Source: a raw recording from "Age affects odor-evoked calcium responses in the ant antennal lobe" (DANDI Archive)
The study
The authors image odour-evoked calcium signals in the antennal lobe of living clonal raider ants (Ooceraea biroi), about two weeks or two months old, to ask whether odour coding differs with age. Ants received five general odorants, two alarm pheromones or paraffin oil solvent.

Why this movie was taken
It is one of many recordings in this collection and was not chosen for what it shows. An 18-day-old worker (young group; clonal line B, ie1-DsRed, ObirOrco-QF2, 15xQUAS-GCaMP6s) was given 48% propionic acid, a general odorant, triggered from 2.4 to 7.4 s. GCaMP6s reports calcium in Orco-positive olfactory sensory axons in the glomeruli. Right antennal lobe; up is lateral, right is anterior, though the picture may be rotated or mirrored. Two-photon; 40 volumes, 1.21 s apart, 0 to 47.18 s; 0.385 µm per pixel. Top row: mean of 4 planes 25-70 µm deep; bottom: 4 planes 85-130 µm deep, with separate contrast. Left: fluorescence. Right: dF/F against the first 3 volumes (the third is at about odour trigger), dark grey no change, brighter a rise, darker a fall. Planes are aligned in x and y only; depth motion and bleaching are uncorrected and can brighten or darken the lobe. Glomeruli outside these planes are missed.

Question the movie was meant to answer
Does calcium in the glomeruli change around the propionic acid stimulus in this young ant, and if so where, when and for how long?

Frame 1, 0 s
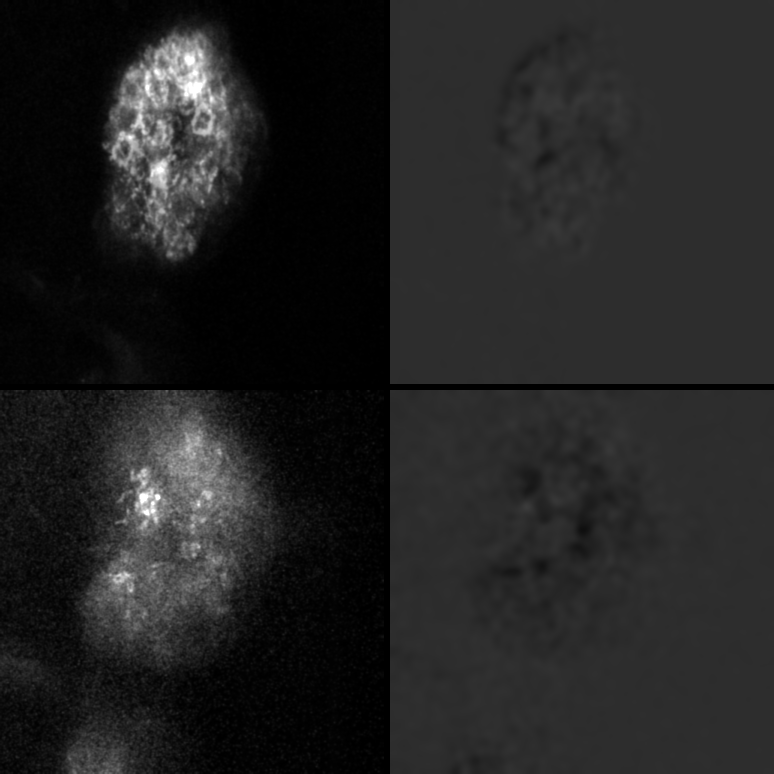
The antennal lobe is the ant's first olfactory relay. Sensory neurons in the antenna send their axons here, and in insects those sharing a receptor generally converge on the same glomerulus, where they synapse onto projection neurons and local interneurons. When an odorant opens receptor-Orco channels, spikes reach the terminals, calcium enters and transmitter is released, so GCaMP6s reports the input to each glomerulus rather than the lobe's output. Clonal raider ants have roughly 500 glomeruli, and in earlier work general odorants activated only small subsets.

Before the odour, the axons already hold enough resting GCaMP6s signal to reveal the anatomy. In the shallow planes the terminals form packed rings with dimmer cores, consistent with sensory endings concentrated at glomerular rims. The deep lobe is hazier, with a few bright, grainy arbors; brightness here mixes sensor level, resting calcium and scattering.

No glomerulus stands out as active. dF/F is nearly flat, and the faint dark patches in the deep planes mean only that this volume sits slightly below a baseline it helps define, perhaps through small depth shifts.

The test is whether propionic acid recruits particular glomeruli. Acids are often detected by ionotropic receptors in other insects, and neurons lacking Orco would be unseen here.

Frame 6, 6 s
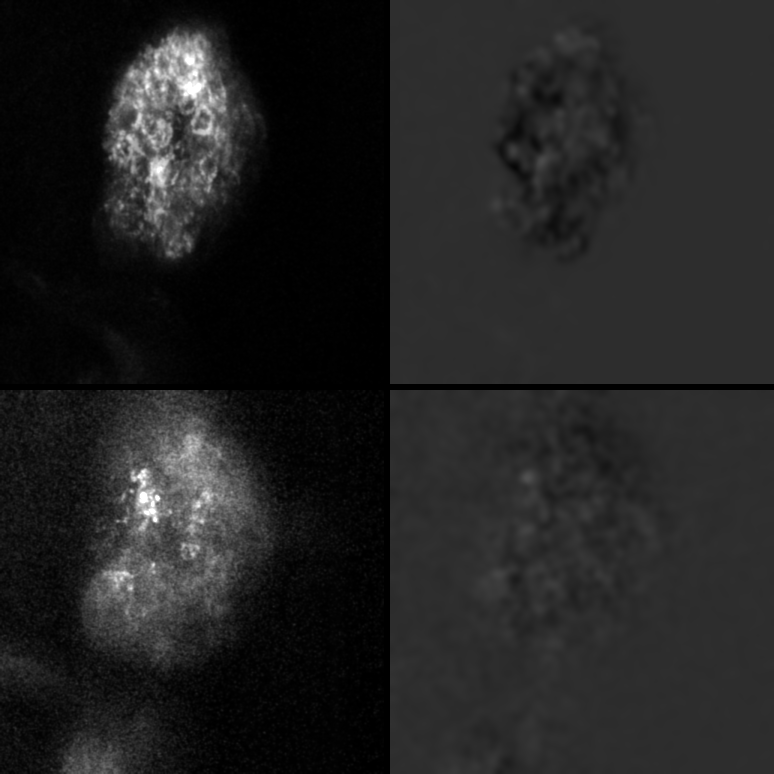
Well over halfway through the odour pulse, the sensory terminals in these planes show no clear calcium rise. GCaMP6s responds to spike bursts within a few hundred milliseconds, so a strongly driven glomerulus should by now brighten as a compact, sustained patch, and none does. The deep lobe's faint brightening at 2 s fades by 6 s; it came at about the trigger, too early to credit to odour, and mostly mirrors the dip at 0 s.

The shallow lobe first moves rather than responds. At 4 s its glomeruli show a mottle of gains and losses in nearly equal amounts, with no change in the mean, while some rings lose definition and neighbours become more complete: a brief depth shift bringing different slices into view. It largely settles by 5 s. A net loss then starts, small but growing, to about 5% at 6 s and strongest along one flank. Movement may be part of it, but fewer terminals calcium-loaded at rest, through local inhibition or silenced receptors, would look the same this early.

Weak input, responding glomeruli outside these planes or an Orco-independent acid pathway all remain possible.

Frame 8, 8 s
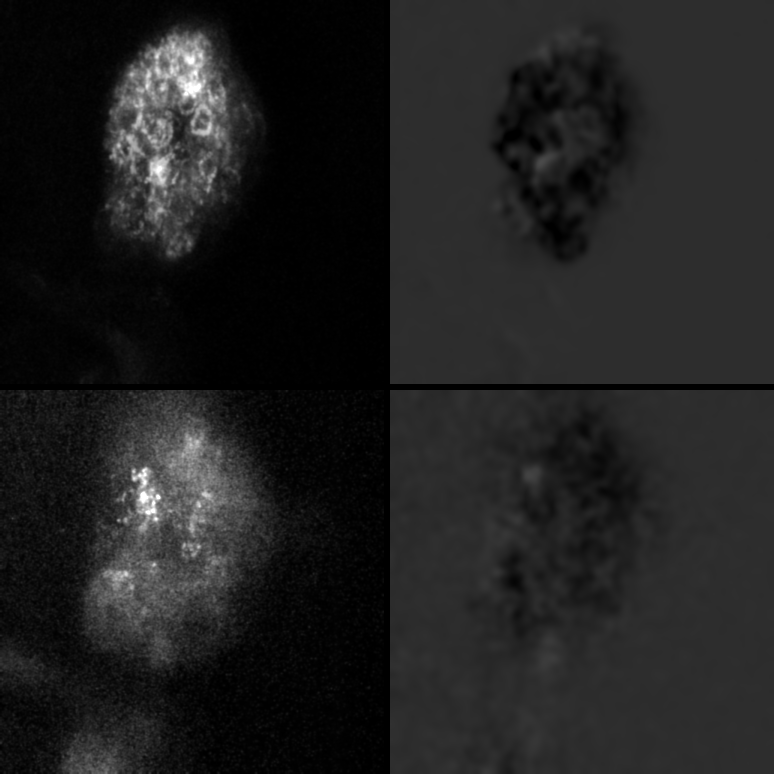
The sensory terminals reach the end of the propionic acid pulse (7.4 s) without a convincing calcium rise. Instead GCaMP6s signal keeps falling: by 8 s it is down about 12% in both the shallow glomeruli and the deep lobe, strongest along one flank and in a patch on the other side.

Most rings keep their shape from 6 to 8 s while dF/F deepens, so the depth shift I favoured earlier explains less of this drop, though it may still add to it. A real fall in terminal calcium is now more plausible. In Drosophila, GABAergic local interneurons inhibit sensory terminals across many glomeruli, and some odorants silence receptor neurons directly, lowering their GCaMP signal (PMC5676773); either could act here, but this is a guess. Bleaching could contribute too, and should not reverse; recovery after the odour would argue against it.

One small spot over a bright deep arbor stays about 10% above baseline at 6, 7 and 8 s. It was already that high at 2 s, as the odour was triggered, so this faint gain is no sign of odour input. A diffuse patch at the edge of the deep lobe also rises slightly, by 5 to 7%, near the end of the pulse.

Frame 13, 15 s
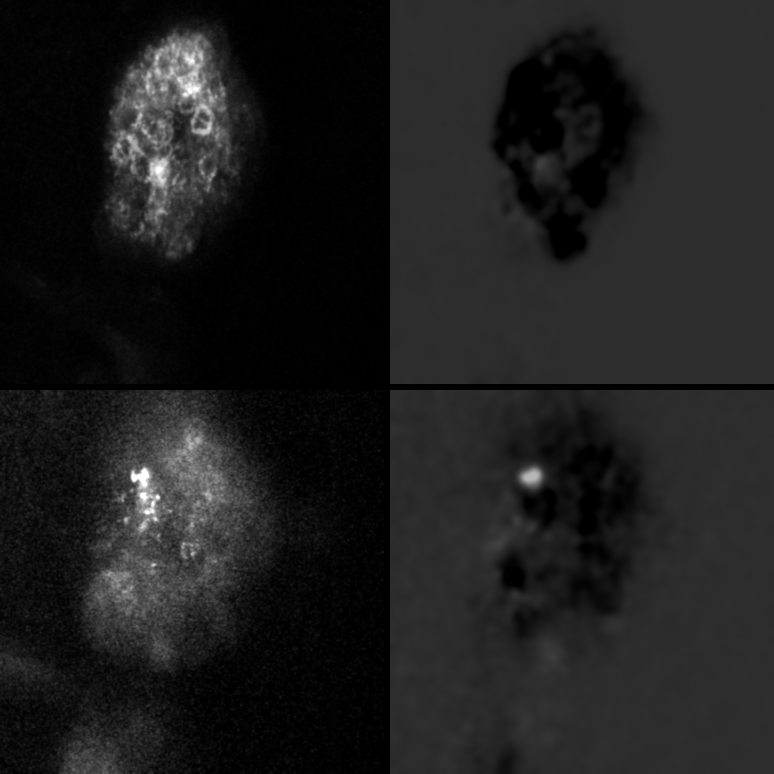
One small territory in the deep lobe now probably shows a late calcium rise. Its GCaMP6s signal steps from about 10 to about 50% above baseline within one volume by 10 s, roughly 2 s after the pulse closes, and reaches about 75% by 15 s. The grains of the bright arbor that form it brighten together, keeping their places and two-lobed outline, and the rest of the lobe does not jump in that volume. A cluster moving into focus could also brighten in place, but so sudden and local a step favours calcium entering these axons. Delayed odour arrival, lingering acid or an off-response could drive it: in Drosophila, sensory axons form odour-specific activity patterns after odour offset (PMC5960692). The lower part of the same arbor loses signal gradually, not in one step.

Elsewhere the terminals keep losing signal, to about 25% below baseline in the shallow lobe, with no recovery 7 s after the odour. Bleaching cannot explain most of this: over the same seconds this ant's shallow glomeruli lost only about 5% in an alarm-pheromone recording. The fall is probably linked to the acid, through inhibited terminals, a direct effect of acid on the sensor or an odour-evoked movement.

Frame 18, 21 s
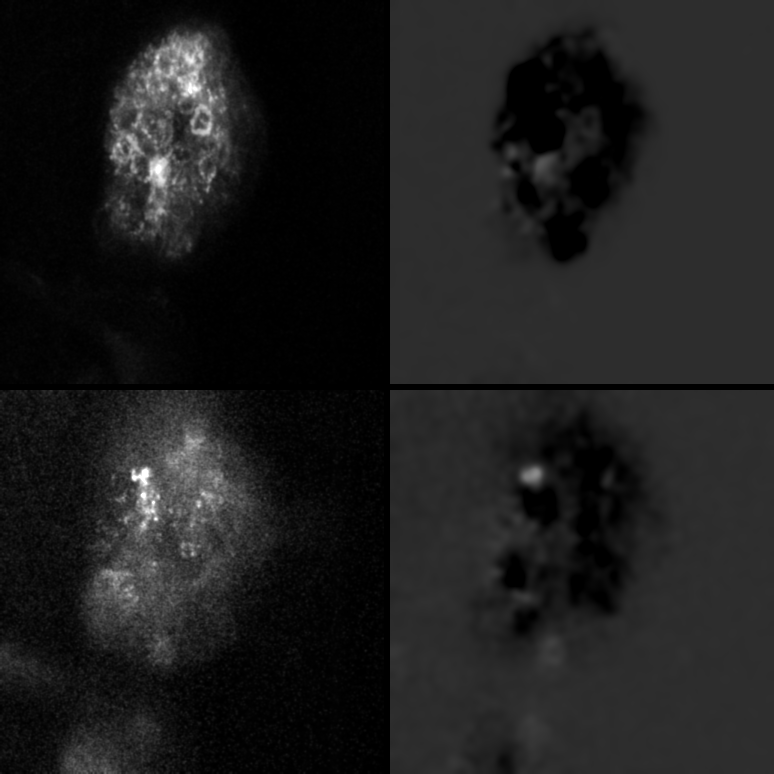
The candidate deep-lobe territory is now losing its raised GCaMP6s signal: it peaks near 80% above baseline at about 16 s, then fades gradually, to a little under 50% by 21 s. This decay is expected if a glomerulus's axons were firing late and are falling silent. It is slow, though. GCaMP6s usually clears within a few seconds once spiking stops, so a real response would need waning input, perhaps from lingering acid, rather than a clean stop.

The loss in the neighbouring part of the arbor widens as the spot fades. An arbor sliding back would lose both changes together, so simple displacement fits less well. Some depth movement does continue: ring-like and grainy terminals sharpen elsewhere in the deep planes, so different tissue is probably entering them. In the shallow lobe a large central glomerulus has lost over a third of its signal and its ring is degrading, while a ring on its flank keeps nearly 90% and its shape.

That unevenness is not what uniform bleaching would give. The broad loss, about 27% in the shallow lobe, has not recovered some 13 s after the odour, so brief inhibition alone is a poor explanation; lasting suppression, acid acting on the sensor or movement remain.

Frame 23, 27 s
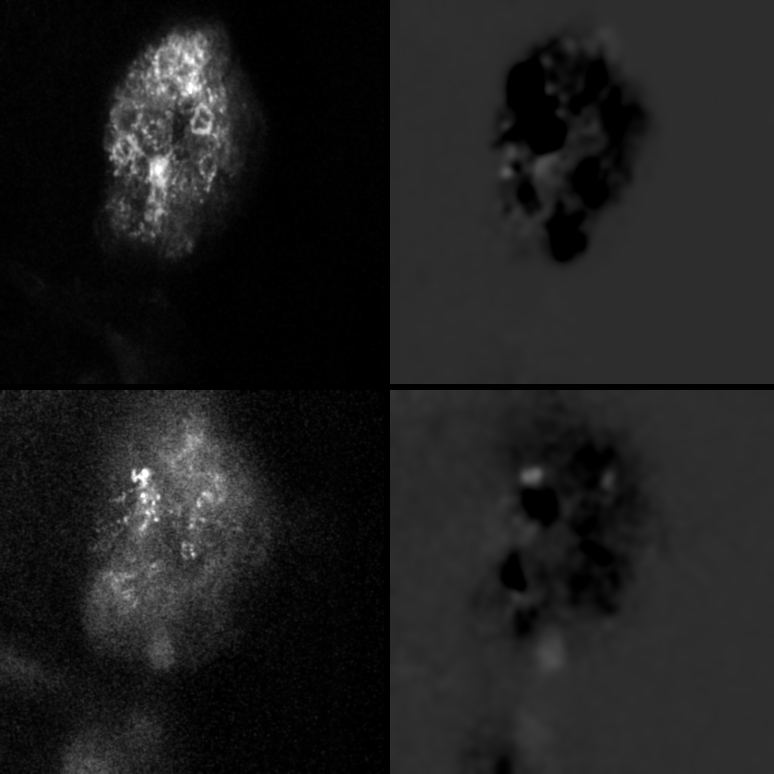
The candidate deep-lobe territory keeps losing GCaMP6s signal: by 27 s it is smaller and dimmer, about 30% above baseline nearly 20 s after the pulse closed. That is a long tail for axons falling silent, because GCaMP6s clears within seconds, so some input probably persists if this is activity. The neighbouring part of the arbor stays strongly reduced.

The broad loss is beginning to ease, unevenly and only by a few percent. Parts of the upper shallow lobe move back toward baseline, with some flicker between volumes, while several sharply bounded dark patches persist. Bleaching would not reverse, so it cannot explain all of the fall. Tissue drifting partly back, or slow relief from suppression, could each do this. The lasting patches look specific to this odour: in a second propionic acid recording from this ant the shallow losses fall in much the same places, and in its alarm-pheromone recording they do not.

The diffuse patch at the edge of the deep lobe, first raised near the end of the pulse, has climbed slowly to about 15% above baseline. It has neither the step nor the decay of a driven glomerulus. Tissue entering the planes is the likelier cause, though weak, lasting input is not excluded.

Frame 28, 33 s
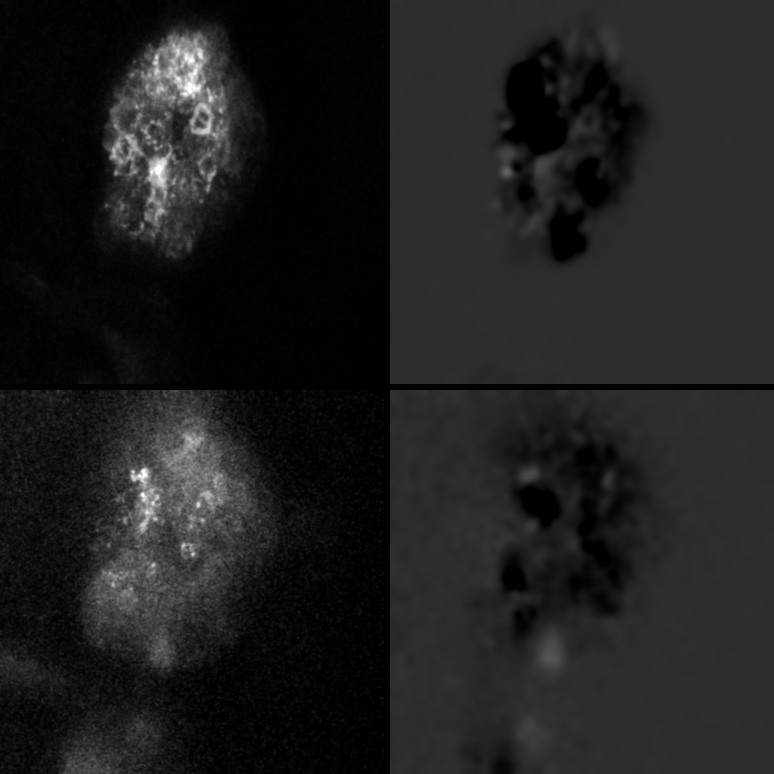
The sensory axons settle rather than start anything new, some 20 to 25 s after the propionic acid pulse. The candidate deep-lobe territory goes on losing GCaMP6s signal and by 33 s is only a faint remnant, about 10% above baseline, while the loss beside it along the arbor stays strong. Its grains fade in place and keep their outline, as calcium input dwindling would give, although slow movement in depth could fade them too.

Movement is clearest elsewhere. A structure outside the deep lobe shows paired gain and loss, as a shifting object would, and one ring near the top of the lobe becomes less defined while another, on the flank, returns toward baseline along its rim. The sharply bounded losses in the shallow glomeruli hold their places, which by itself does not separate movement from lasting suppression. The patch at the lobe's edge has reached about 20% above baseline and stays there without a calcium-like rise or decay, so I still read it as displaced tissue.

The shallow lobe as a whole continues to ease slightly, to about 22% below baseline. The deep flank only flickers between volumes, so no clear recovery shows there.

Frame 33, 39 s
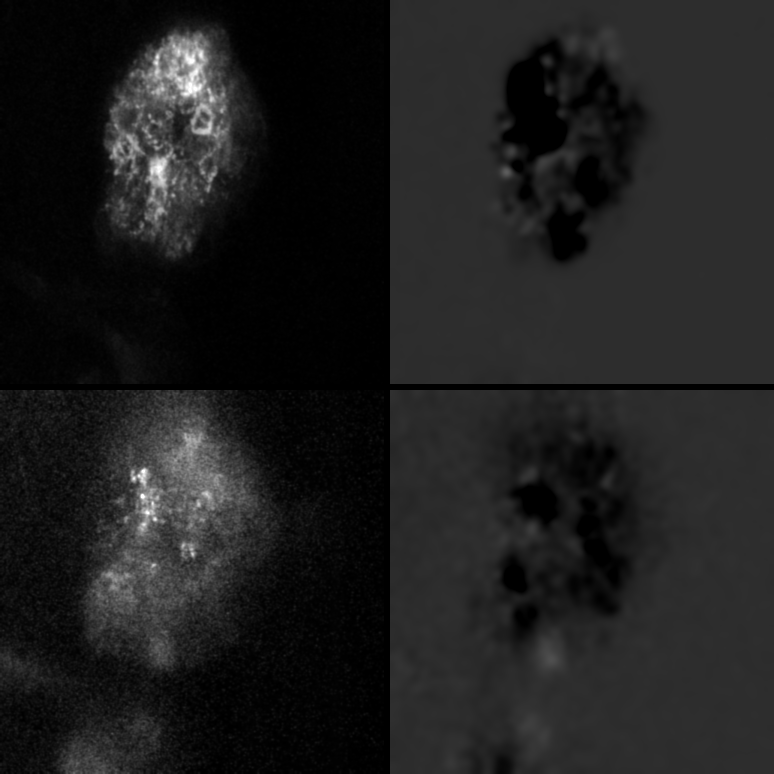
The sensory axons show no new calcium response 26 to 32 s after the propionic acid pulse; the lobe is largely holding its state. In the candidate deep-lobe territory, the raised GCaMP6s signal has shrunk to a trace at baseline level, barely above its surroundings, while the loss beside it along the arbor persists. If this was an odour response, its input has almost ended. The lasting neighbouring loss means that part of the arbor has not returned to its starting position or brightness; a similar loss there in this ant's alarm-pheromone recording suggests it is not specific to propionic acid.

The patch at the deep lobe's edge dims slightly from about 36 s, while the paired gain and loss in the structure outside the lobe stay about the same. The patch is still raised, and its slow course does not look like a glomerulus switching on or off.

The deep flank darkens at 36 s and lightens again by 38 s, so it is still only flickering. The sharply bounded shallow losses hold their places, with no sign of the recovery expected if short-lived inhibition were ending.

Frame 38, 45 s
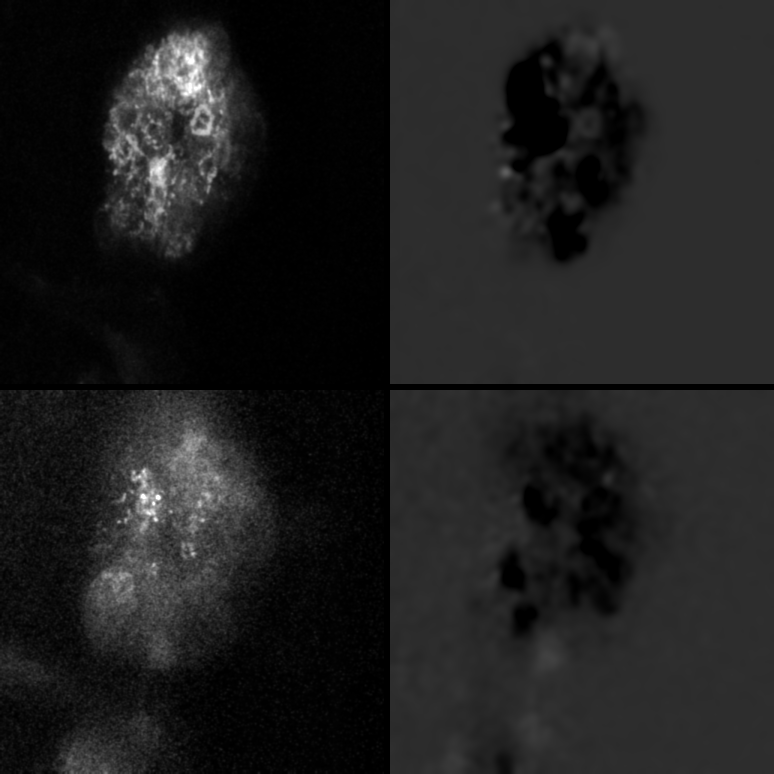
The sensory axons give no new odour response 32 to 38 s after the pulse, and the candidate deep-lobe territory can no longer be told from its surroundings. The loss beside it persists until about 42 s, then shrinks within one volume at 44 s while the arbor's bright grains rearrange. That sudden partial return fits a displaced lower arbor. It comes after the gain next to it had already faded, so the two do not ease together, and a late calcium response in the upper territory remains likelier than one sliding arbor explaining both.

From 41 to 42 s GCaMP6s signal dips across most of the shallow lobe, by about 5% of baseline, and at 42 s one flank glomerulus shows as a crisp, closed ring; by 44 s both changes have largely reversed. Altered firing would not redraw a ring, so this is probably a brief depth movement, showing that movement alone can produce lobe-wide darkening. The sharply bounded losses persist, and the edge patch keeps dimming. So far, no glomerulus in these planes shows a convincing response during the propionic acid pulse itself.

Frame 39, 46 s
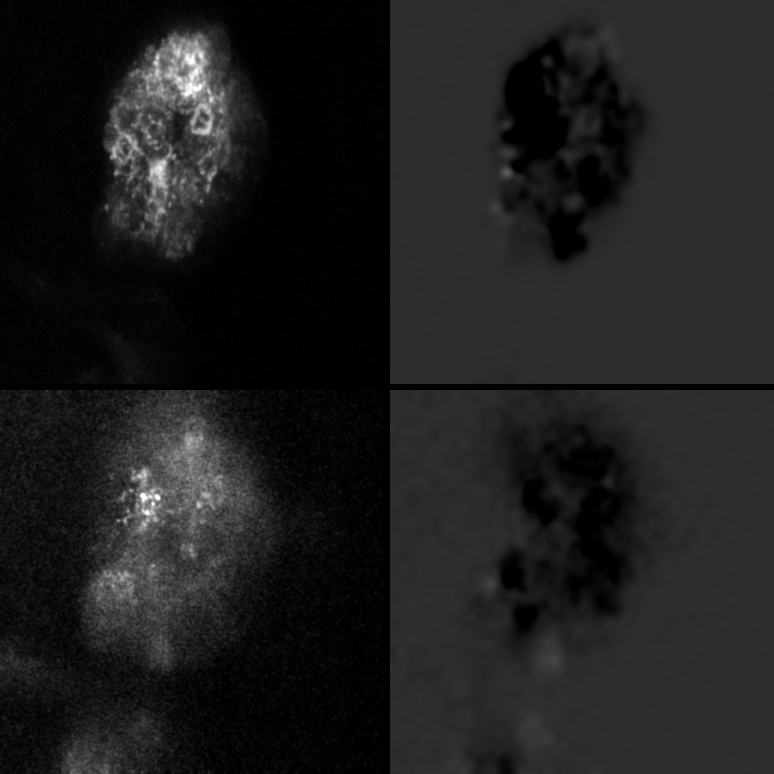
The sensory axons show no new odour response about 39 s after the propionic acid pulse closed. Between these volumes, the deep lobe darkens slightly at its top, and a faint gain appears beside a sharply bounded loss on its flank. There the terminals look less ring-like and more grainy, so a small depth shift is more likely than renewed firing, and one volume is no more than flicker.

The bright arbor's grains rearrange again and its neighbouring loss has stopped shrinking. The shallow losses persist, about 24% below baseline on average. Bleaching alone would leave much less: this ant's alarm-pheromone recording ends only about 8% down. Lasting suppression of the terminals, acid acting on the sensor and movement are not separated here.

Overall, no glomerulus in these planes shows a convincing calcium rise during the odour. The deep territory's step near 10 s is the best candidate for a response, and a late one. Responses in missed glomeruli or through Orco-independent neurons remain untested.

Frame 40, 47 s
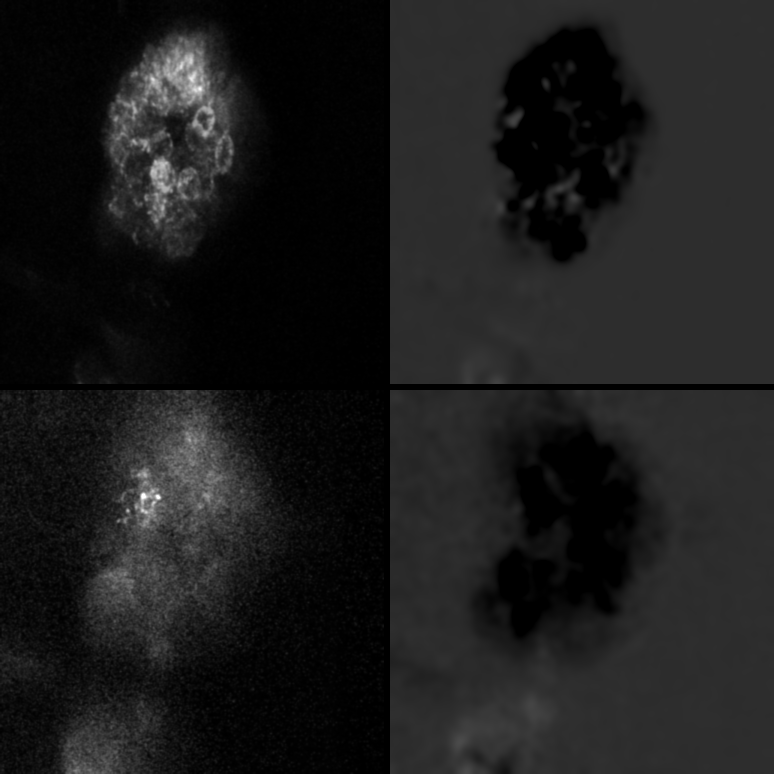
The antennal lobe appears to have shifted abruptly in depth within the last volume, carrying different glomeruli into view, rather than its sensory axons falling silent together. GCaMP6s signal drops across nearly the whole shallow lobe and much of the deep lobe. At the same time several glomerular outlines are redrawn: closed rings appear on one flank and near the centre, where 46 s showed only fragments, while other rings break up. Lower terminal calcium would dim the rings in place, and bleaching would not act this fast. Structures outside the lobe brighten at both depths, as a moving brain would produce. Muscle contraction or a shift in body-fluid pressure may have pushed it, but that is a guess.

The jump resembles the 42 s dip but is larger, and the recording ends before any return could show. It comes about 40 s after the odour, so it adds no evidence for a propionic acid response.

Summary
Orco-positive sensory axons carry odour signals from the antenna into antennal-lobe glomeruli, where calcium entry drives transmitter release and raises GCaMP6s fluorescence. At 0 s, resting signal outlines ring-shaped shallow glomeruli and grainy deep arbors. During the propionic acid pulse (2.4-7.4 s) no glomerulus brightens convincingly; after a brief shift at 4 s, signal falls from about 5 s, by 12% at 8 s and 25% at 15 s. One deep territory, at the end of a bright arbor, steps from about 10 to 50% above baseline by 10 s, peaks near 80% at 16 s, and fades to baseline by about 39 s. Sharply bounded shallow losses persist, while the lobe eases by a few percent from about 25 s. Redrawn rings show that the lobe moves in depth, briefly at 42 s and strongly at 47 s. The fall is probably linked to the acid: a second propionic acid recording from this ant repeats its shallow map, whereas its alarm-pheromone recording loses under 10%. Bleaching is therefore a small part; suppressed terminals, acid acting on the sensor and a repeatable movement are not separated.

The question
The movie answers partly. No glomerulus in these planes shows a clear calcium rise during propionic acid. Afterwards one small deep territory probably does: abrupt at 10 s, strongest near 16 s, half gone by about 22 s, at baseline by 39 s. Its grains brighten in place while the rest of the lobe does not jump. The second propionic acid recording again shows a rise in this arbor after the odour, from about 11 s, but in the neighbouring part. The alarm-pheromone recording shows only a gain of about 20% there, beside a loss, so movement could mimic a small gain. Most other glomeruli lose signal from about 5 s to the end; whether that is lower calcium is open. Without a solvent control and with unseen glomeruli, the full response to this acid is not established.

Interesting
1. The candidate territory's activity peaks after the odour. It could be delayed input, lingering acid or an off-response; in Drosophila, sensory axons carry odour-specific patterns after offset (PMC5960692). Confidence is moderate that calcium rose, low on the cause. Repeated acid and paraffin oil trials, with motion corrected in depth using a calcium-insensitive label in the same axons, would test this.

2. Shallow glomeruli lose signal in a repeatable pattern: a large central one drops by almost half while a neighbouring ring loses about a tenth. Odorants can silence Drosophila receptor neurons (PMC5676773), and bath propionate is known to acidify cells, including Drosophila nerve terminals (PMC4282566); whether vapour does so in this brain is a guess. The repeat makes a link to the acid likely; the mechanism is unknown. A pH reporter and a calcium-insensitive label in these axons, with solvent trials, would separate them.

3. The lobe moves abruptly at 42 and 47 s, with outside structures also brightening at 47 s. Muscle contraction or haemolymph pressure could drive this. Movement is likely, its cause unknown. Faster volume imaging with simultaneous recording of muscle activity, with and without odour, would test it.

